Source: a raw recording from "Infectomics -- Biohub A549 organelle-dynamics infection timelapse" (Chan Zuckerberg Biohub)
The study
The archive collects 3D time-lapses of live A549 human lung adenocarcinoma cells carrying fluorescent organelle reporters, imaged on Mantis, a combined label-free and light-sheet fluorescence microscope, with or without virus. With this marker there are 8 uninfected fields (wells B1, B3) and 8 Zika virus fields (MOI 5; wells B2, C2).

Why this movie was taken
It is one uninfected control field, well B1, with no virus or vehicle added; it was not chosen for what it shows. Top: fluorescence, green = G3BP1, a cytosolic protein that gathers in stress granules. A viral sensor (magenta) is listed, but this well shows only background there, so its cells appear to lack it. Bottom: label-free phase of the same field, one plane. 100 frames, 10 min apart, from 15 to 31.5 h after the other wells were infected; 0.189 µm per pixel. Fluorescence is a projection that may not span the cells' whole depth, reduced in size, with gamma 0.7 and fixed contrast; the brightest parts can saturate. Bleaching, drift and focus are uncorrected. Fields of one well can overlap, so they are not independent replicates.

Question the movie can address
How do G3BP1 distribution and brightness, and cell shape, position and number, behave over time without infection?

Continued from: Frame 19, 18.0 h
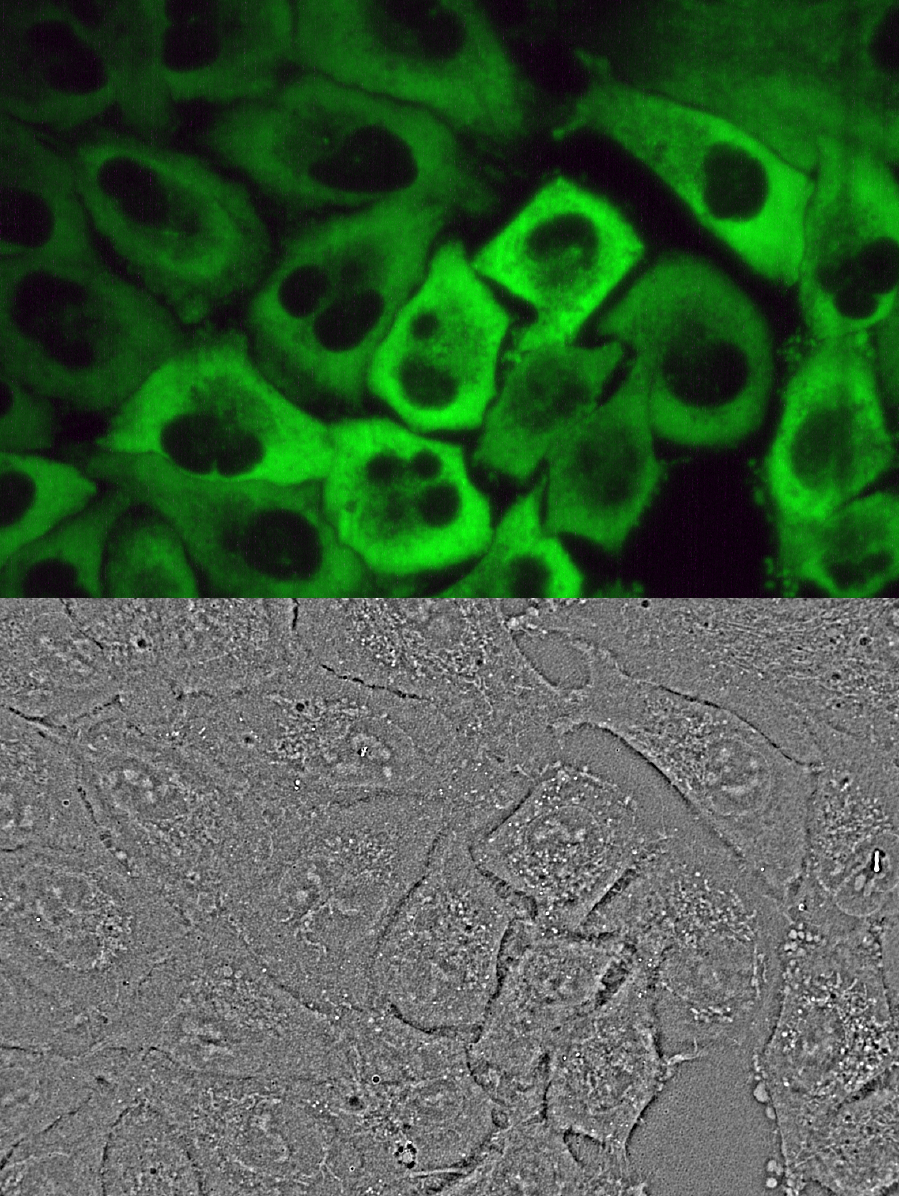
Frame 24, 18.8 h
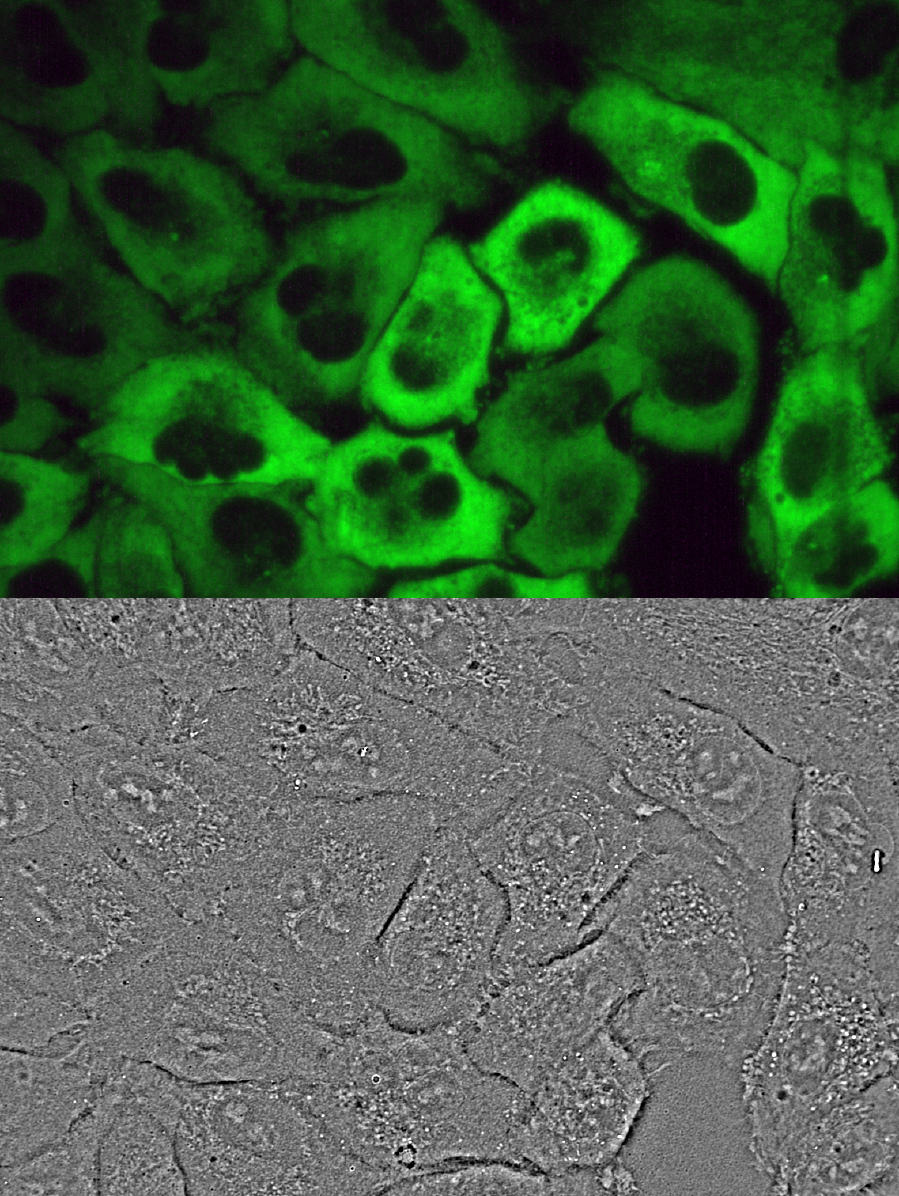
The two dim cells go through another full cycle of detaching and rejoining. By 18.2 h they have pulled apart from each other, the upper one into a narrow spindle and the lower into a fibre-fringed polygon. The upper cell reaches its round neighbour again by 18.3 h, and by 18.5 h the pair has rebuilt a broad mutual contact, which they keep as they spread. The bright cell at the bottom withdraws its point by 18.3 h, and the bright compact cell pulls back its foot and rounds its base. Contact loss again precedes spreading without division, which supports alternating contraction and protrusion.

Around the upper gap, the daughter retracts its knobbly process into a blunt end. The oval bare patch has largely closed, and phase shows thin lamellae crossing part of the strip below, too thin to register much G3BP1.

G3BP1 stays dispersed. A mottled brighter patch beside the daughter's nucleus and isolated specks elsewhere could be small condensates, but no widespread granule response develops. Round G3BP1-free pits in the bright compact cell are probably vacuoles or lipid droplets.

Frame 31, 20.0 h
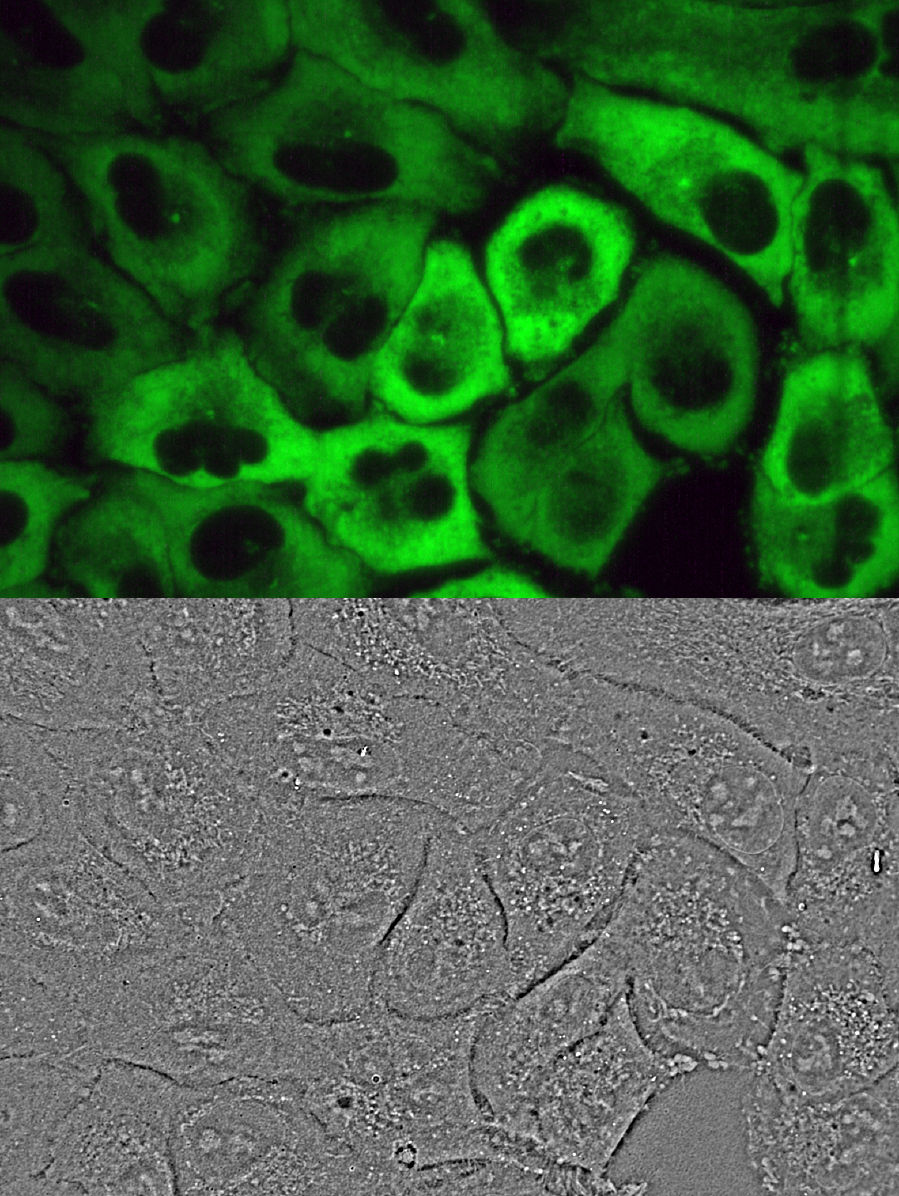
The two dim cells stop their detach-and-rejoin cycling and keep their mutual contact throughout this interval, probably because their junctions and substrate adhesions now balance contraction. They spread as a pair: by 19.7 h they fill the notch and triangular opening beside the cell with the multipart nucleus, while a strip of cytoplasm stays pressed against the round neighbour. A small ruffle pushes into the lower gap at 19.7 h but is gone by 19.8 h, so that gap stays open. The bright compact cell loses its corners and becomes oval, consistent with cortical tension. Phase shows granular cell margins across most of the upper gap, so thin lamellae have probably closed it.

G3BP1 stays diffuse. Several cells keep one speck beside the nucleus; the daughter's is again distinct. A single, lasting juxtanuclear focus could mark a centrosomal region or small aggregate, and fits poorly with a stress-granule response. The cell beside the daughter changes from a lobed to an oval nuclear outline, with a brief return at 19.7 h, so some lobing is reversible deformation or focus, not multiple nuclei.

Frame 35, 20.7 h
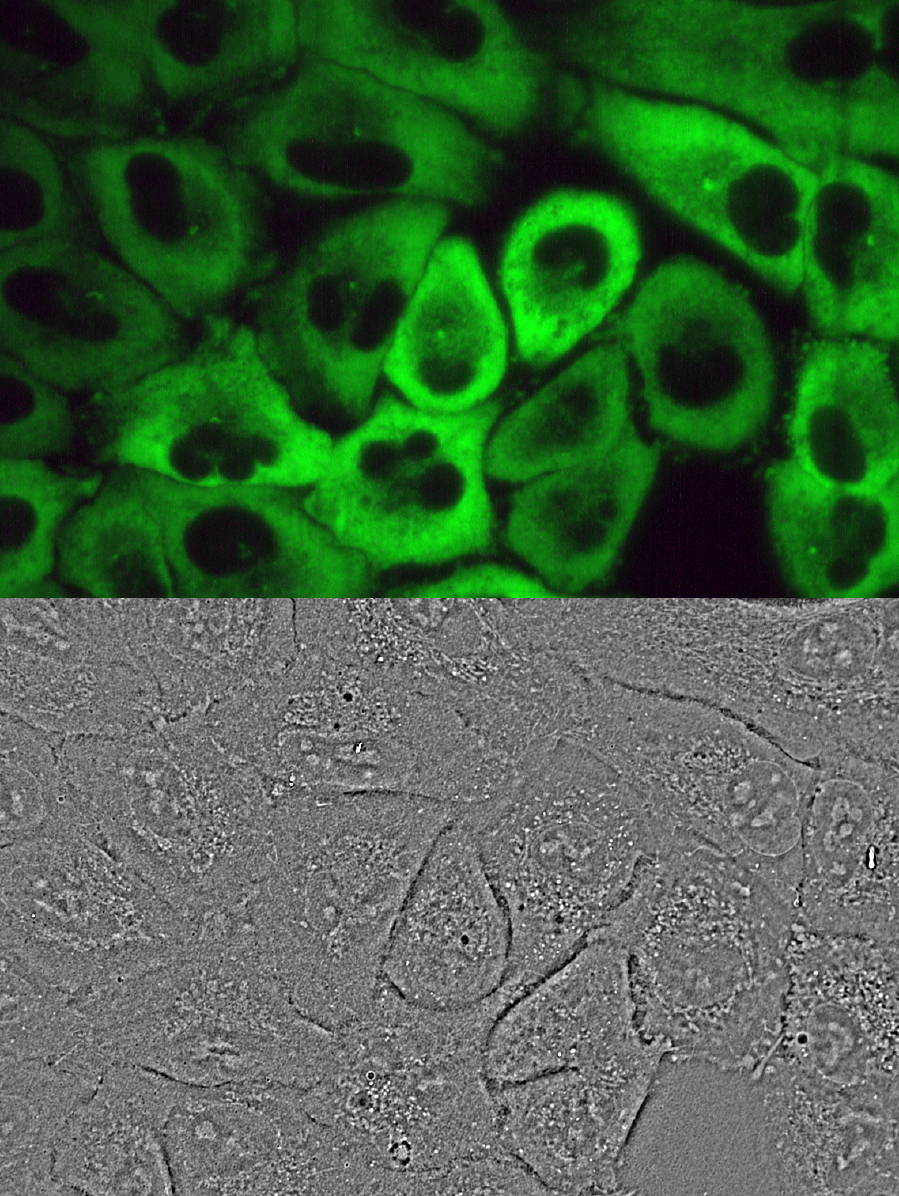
The two dim cells resume their detach-and-rejoin cycling, so the earlier stable contacts were a pause, not a lasting balance. They still spread as a pair at 20.2 h, but by 20.3 h a cleft opens between them, partly closes by 20.5 h, then reopens wider by 20.7 h as the upper cell also peels off the round neighbour. That neighbour pushes a corner toward the lower gap at 20.2 to 20.3 h, then withdraws into an oval fringed with beaded material, probably retraction fibres. Actomyosin contraction outpacing adhesion could explain both.

The teardrop cell beside the bright compact cell smooths its corners, while the cell with the lobed nucleus develops a ragged, fringed upper edge. The daughter presses against its right-hand neighbour, and its nucleus is notched on that side by 20.7 h, which fits mechanical deformation.

G3BP1 stays dispersed. Single juxtanuclear specks persist in the daughter and the teardrop cell, and a small focus over the bright compact cell's nucleus could be cytoplasm in a nuclear fold. Neither pattern resembles a stress response.

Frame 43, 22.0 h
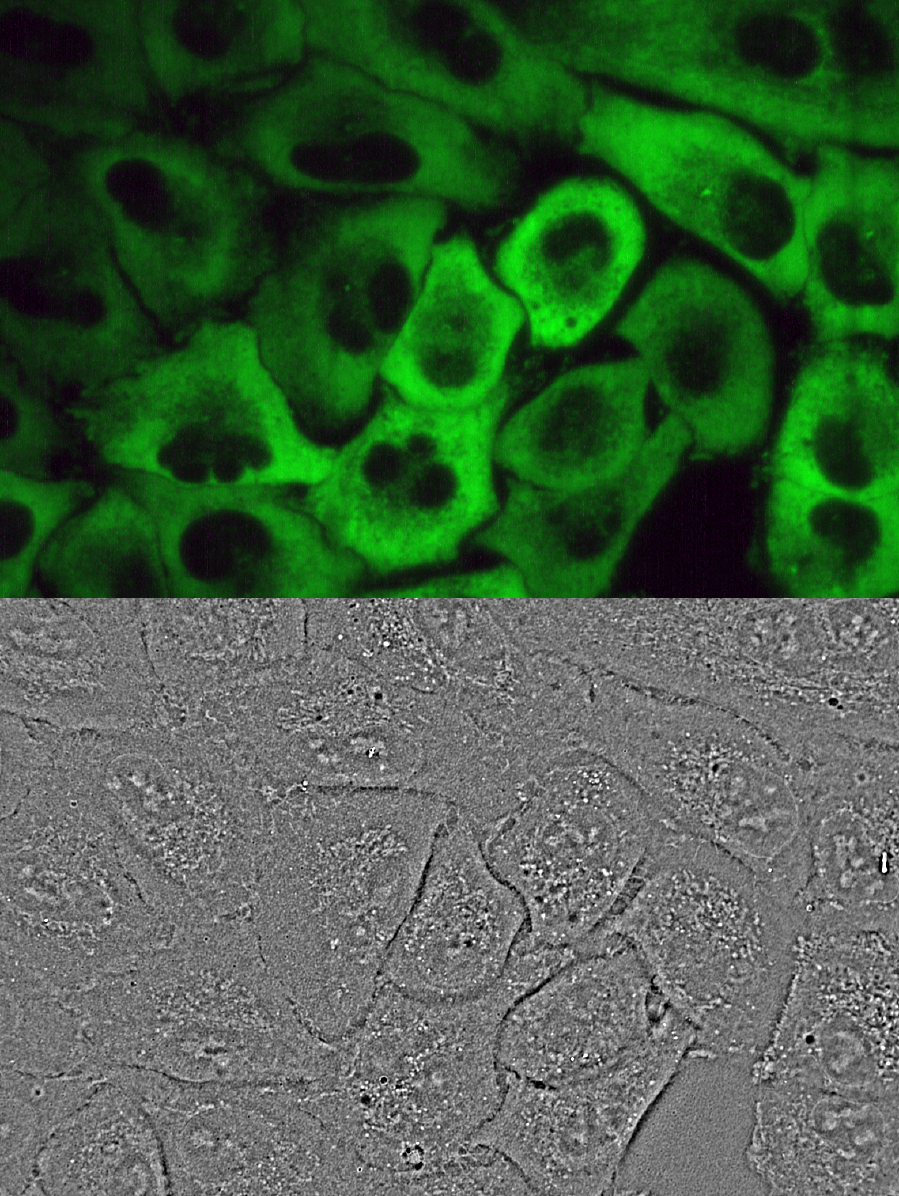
The two dim cells detach from the round neighbour and rejoin it again. The upper cell first stretches toward the bright compact cell as its mutual cleft with its partner closes by 21.2 h. By 21.3 h a gap runs along the whole round neighbour, and by 21.5 h the upper cell has pulled in its tip and become oval. The lower cell then sends a pointed process along the lower gap. Both touch the round neighbour again by 22.0 h, enclosing a small hole between the three cells. This order fits contraction followed by actin-driven protrusion, and the contacts probably fail before junctions mature.

The teardrop cell becomes angular, pushing a corner against the bright compact cell. The cell with the lobed nucleus spreads a fringed margin leftward.

The daughter's nuclear notch is gone at 20.8 h, reappears at 21.0 h and smooths again by 21.2 h, so the deformation is reversible and repeats while the cell presses against its neighbour. The bright compact cell's nucleus appears kidney-shaped around a cytoplasmic tongue, supporting a fold over a granule.

G3BP1 stays dispersed. The daughter and the cell beside it each keep a single juxtanuclear speck. Dimmer cells on the left probably reflect focus or illumination.

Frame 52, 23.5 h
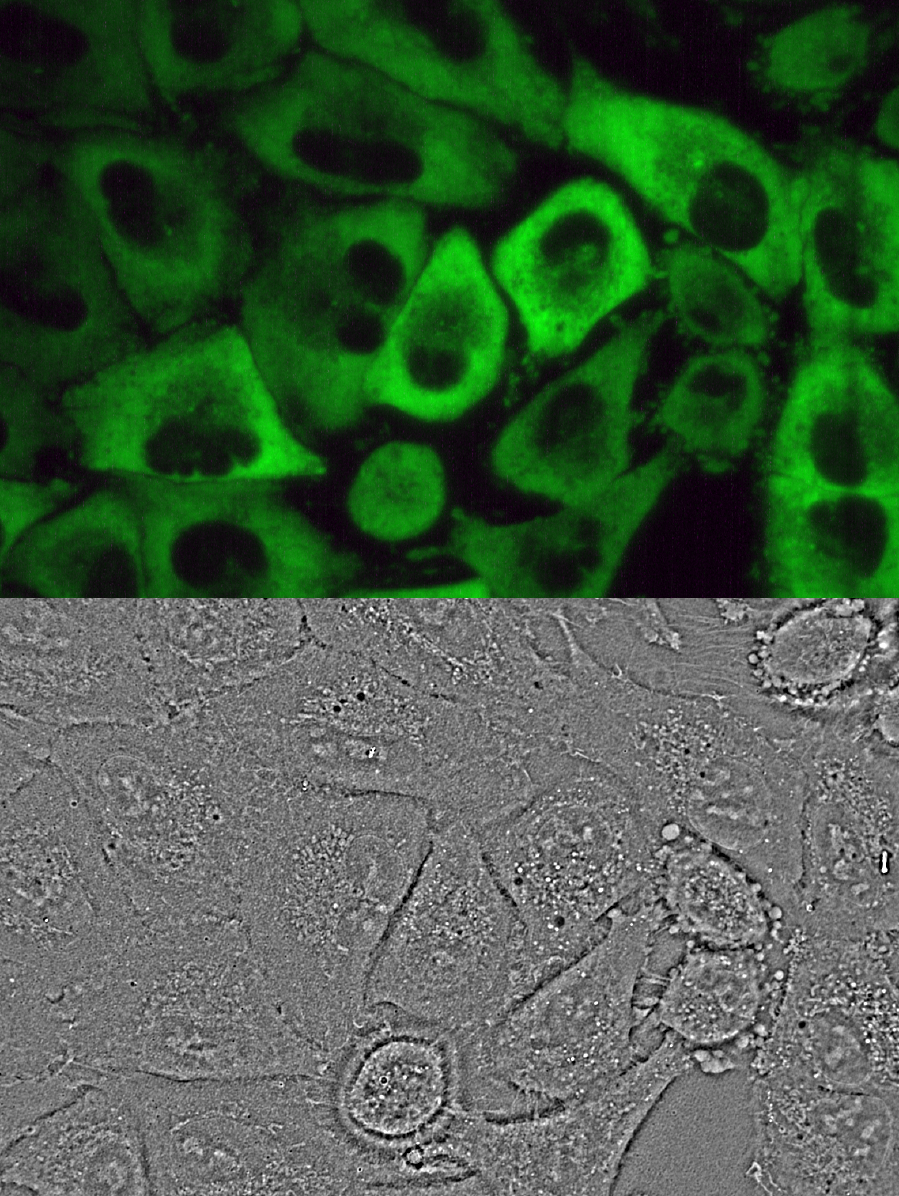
Mitosis takes over several parts of the monolayer. The round neighbour pulls in its margins by 22.3 h and becomes a sphere by 22.5 h, with G3BP1 filling the former nuclear area, so its nuclear envelope has probably broken down. It is still undivided at 22.8 h and cleaves within the next 10 minutes into ragged, blebbing daughters. G3BP1-poor nuclei are visible again from about 23.2 h and clear by 23.5 h. Similar blebbing here strengthens the late-cytokinesis reading of the lower-right cell at 18.0 h.

The large cell at the upper right also divides. It has two G3BP1-poor compartments until 22.5 h, so it may be binucleate or have a deeply lobed nucleus. Both fill with G3BP1 by 22.7 h, while the cell is still pulling in long margins; it is rounded by 23.2 h, leaving fibres across newly bare substrate. At 23.3 h its outline is notched like a furrow, and by 23.5 h two blebbing bodies lie there, one partly out of view.

The cell with the multipart nucleus stays spread until 23.3 h, then is a sphere filled with G3BP1 by 23.5 h. It is probably entering mitosis, where extra centrosomes, if present, could make division multipolar. The upper dim cell meanwhile stretches a tip into the space the round neighbour gave up. No stress granules form in any rounding cell.

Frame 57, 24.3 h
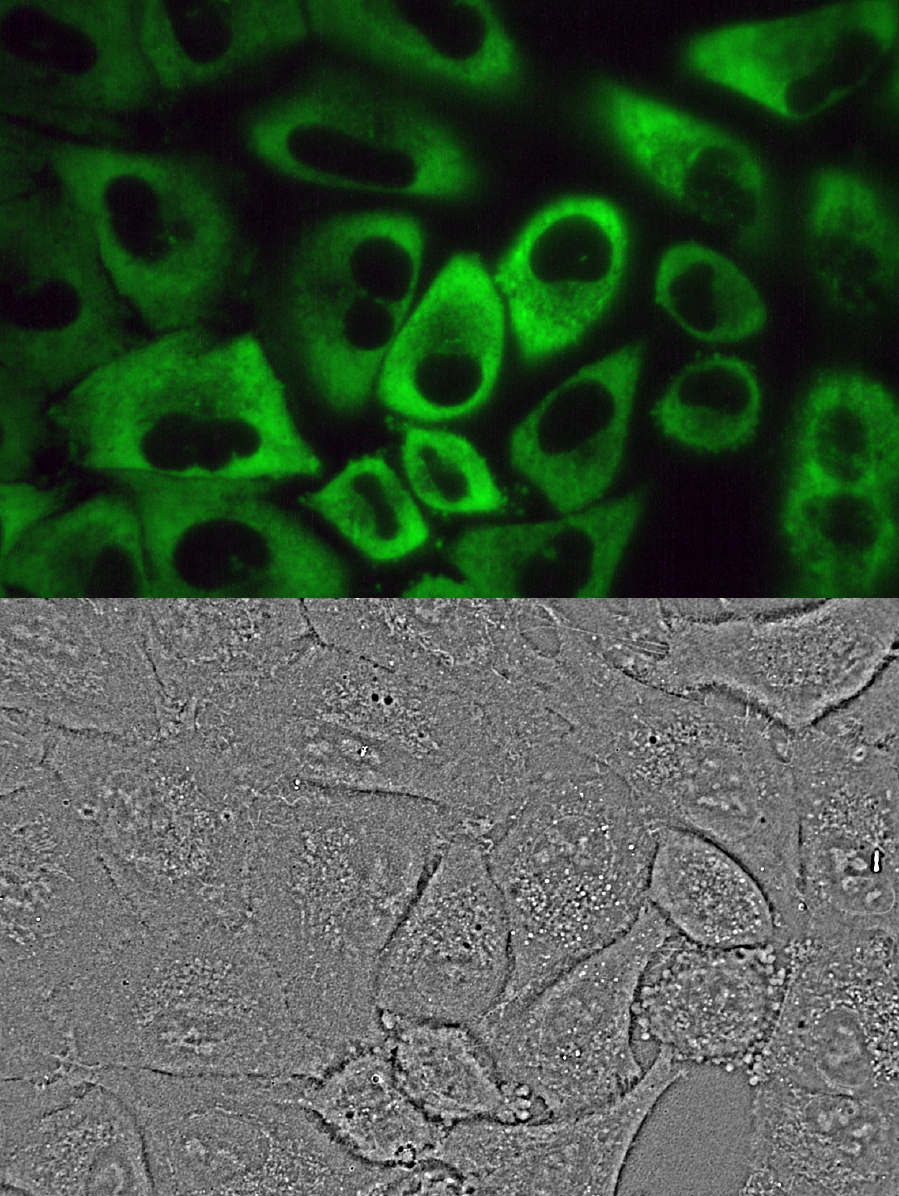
The cell with the multipart nucleus completes mitosis. At 23.7 h thin G3BP1-poor bars branch through the sphere instead of forming one straight band; if they are chromosomes, which no marker here shows, they may be unaligned or arranged on more than one axis. The cell stays spherical through 23.8 h, then cleaves within 10 minutes into two blebbing bodies. By 24.3 h both are angular and re-spreading, and each excludes G3BP1 from one elongated nucleus, so nuclear envelopes and import have probably recovered within about 20 to 30 minutes. Two visible daughters argue against a three-way split, but not against a multipolar stage that resolved into two.

The round neighbour's daughters recover unequally: the upper loses its blebs and becomes a smooth lens, while the lower stays bleb-fringed, perhaps because its cortex is still tense or it adheres more slowly. The blebbed upper-right daughter smooths by 23.7 h and spreads into a broad, angular sheet by 24.0 h. Its G3BP1-free area is small at first and shows two joined compartments by 24.2 to 24.3 h, like the cell it came from, which supports post-mitotic recovery over apoptosis.

G3BP1 stays dispersed, without a granule response. The apparent cell shrinkage at 24.3 h is a focus change, since phase still shows cells in contact.

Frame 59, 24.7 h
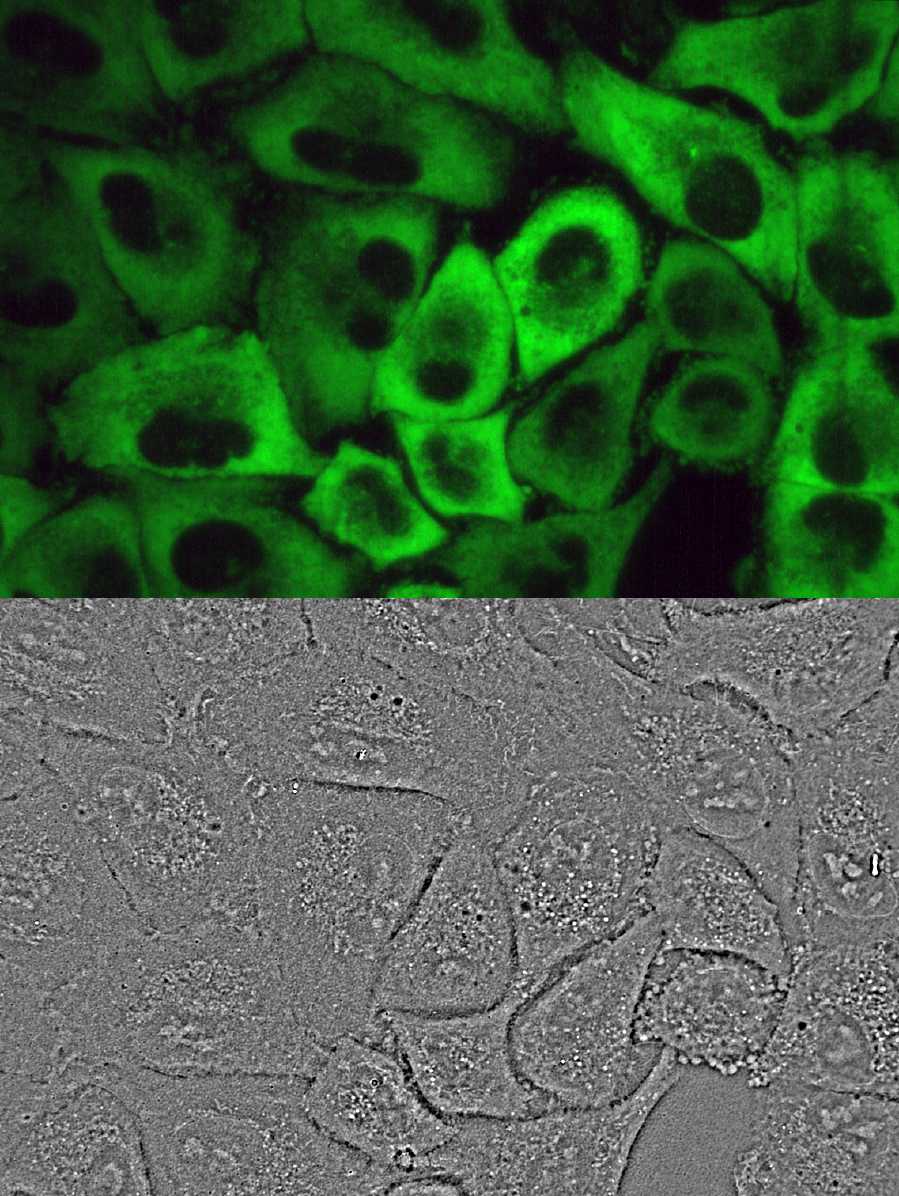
The daughters of the two recent divisions keep rebuilding an adherent shape, at different rates. The right-hand daughter of the multipart cell loses most of its blebs and becomes a smooth four-cornered cell by 24.7 h, pressing against the teardrop cell, while its sister spreads more modestly. The right-hand daughter's elongated G3BP1-poor area resolves into two rounded compartments at 24.5 h and about three at 24.7 h, recalling the mother's multipart nucleus, although the changing focus plane could produce part of this; the sister's stays one long band.

The round neighbour's upper daughter turns from a lens into an angular cell by 24.5 h and then broadens, whereas the lower one is still compact and fringed with G3BP1-positive blebs about 1.7 h after cleavage. Its cortex probably remains contractile or its adhesions weak; closely packed neighbours could also limit spreading.

The upper dim cell withdraws its lower corner and rounds its base as the daughter beside it spreads, so the two may be trading substrate.

G3BP1 stays diffuse, and the older daughter's juxtanuclear speck persists. The sudden widening and contact between cells in fluorescence mostly reflects focus nearer the substrate, since phase outlines change far less; haze over several nuclei is therefore probably underlying cytoplasm, not nuclear entry.

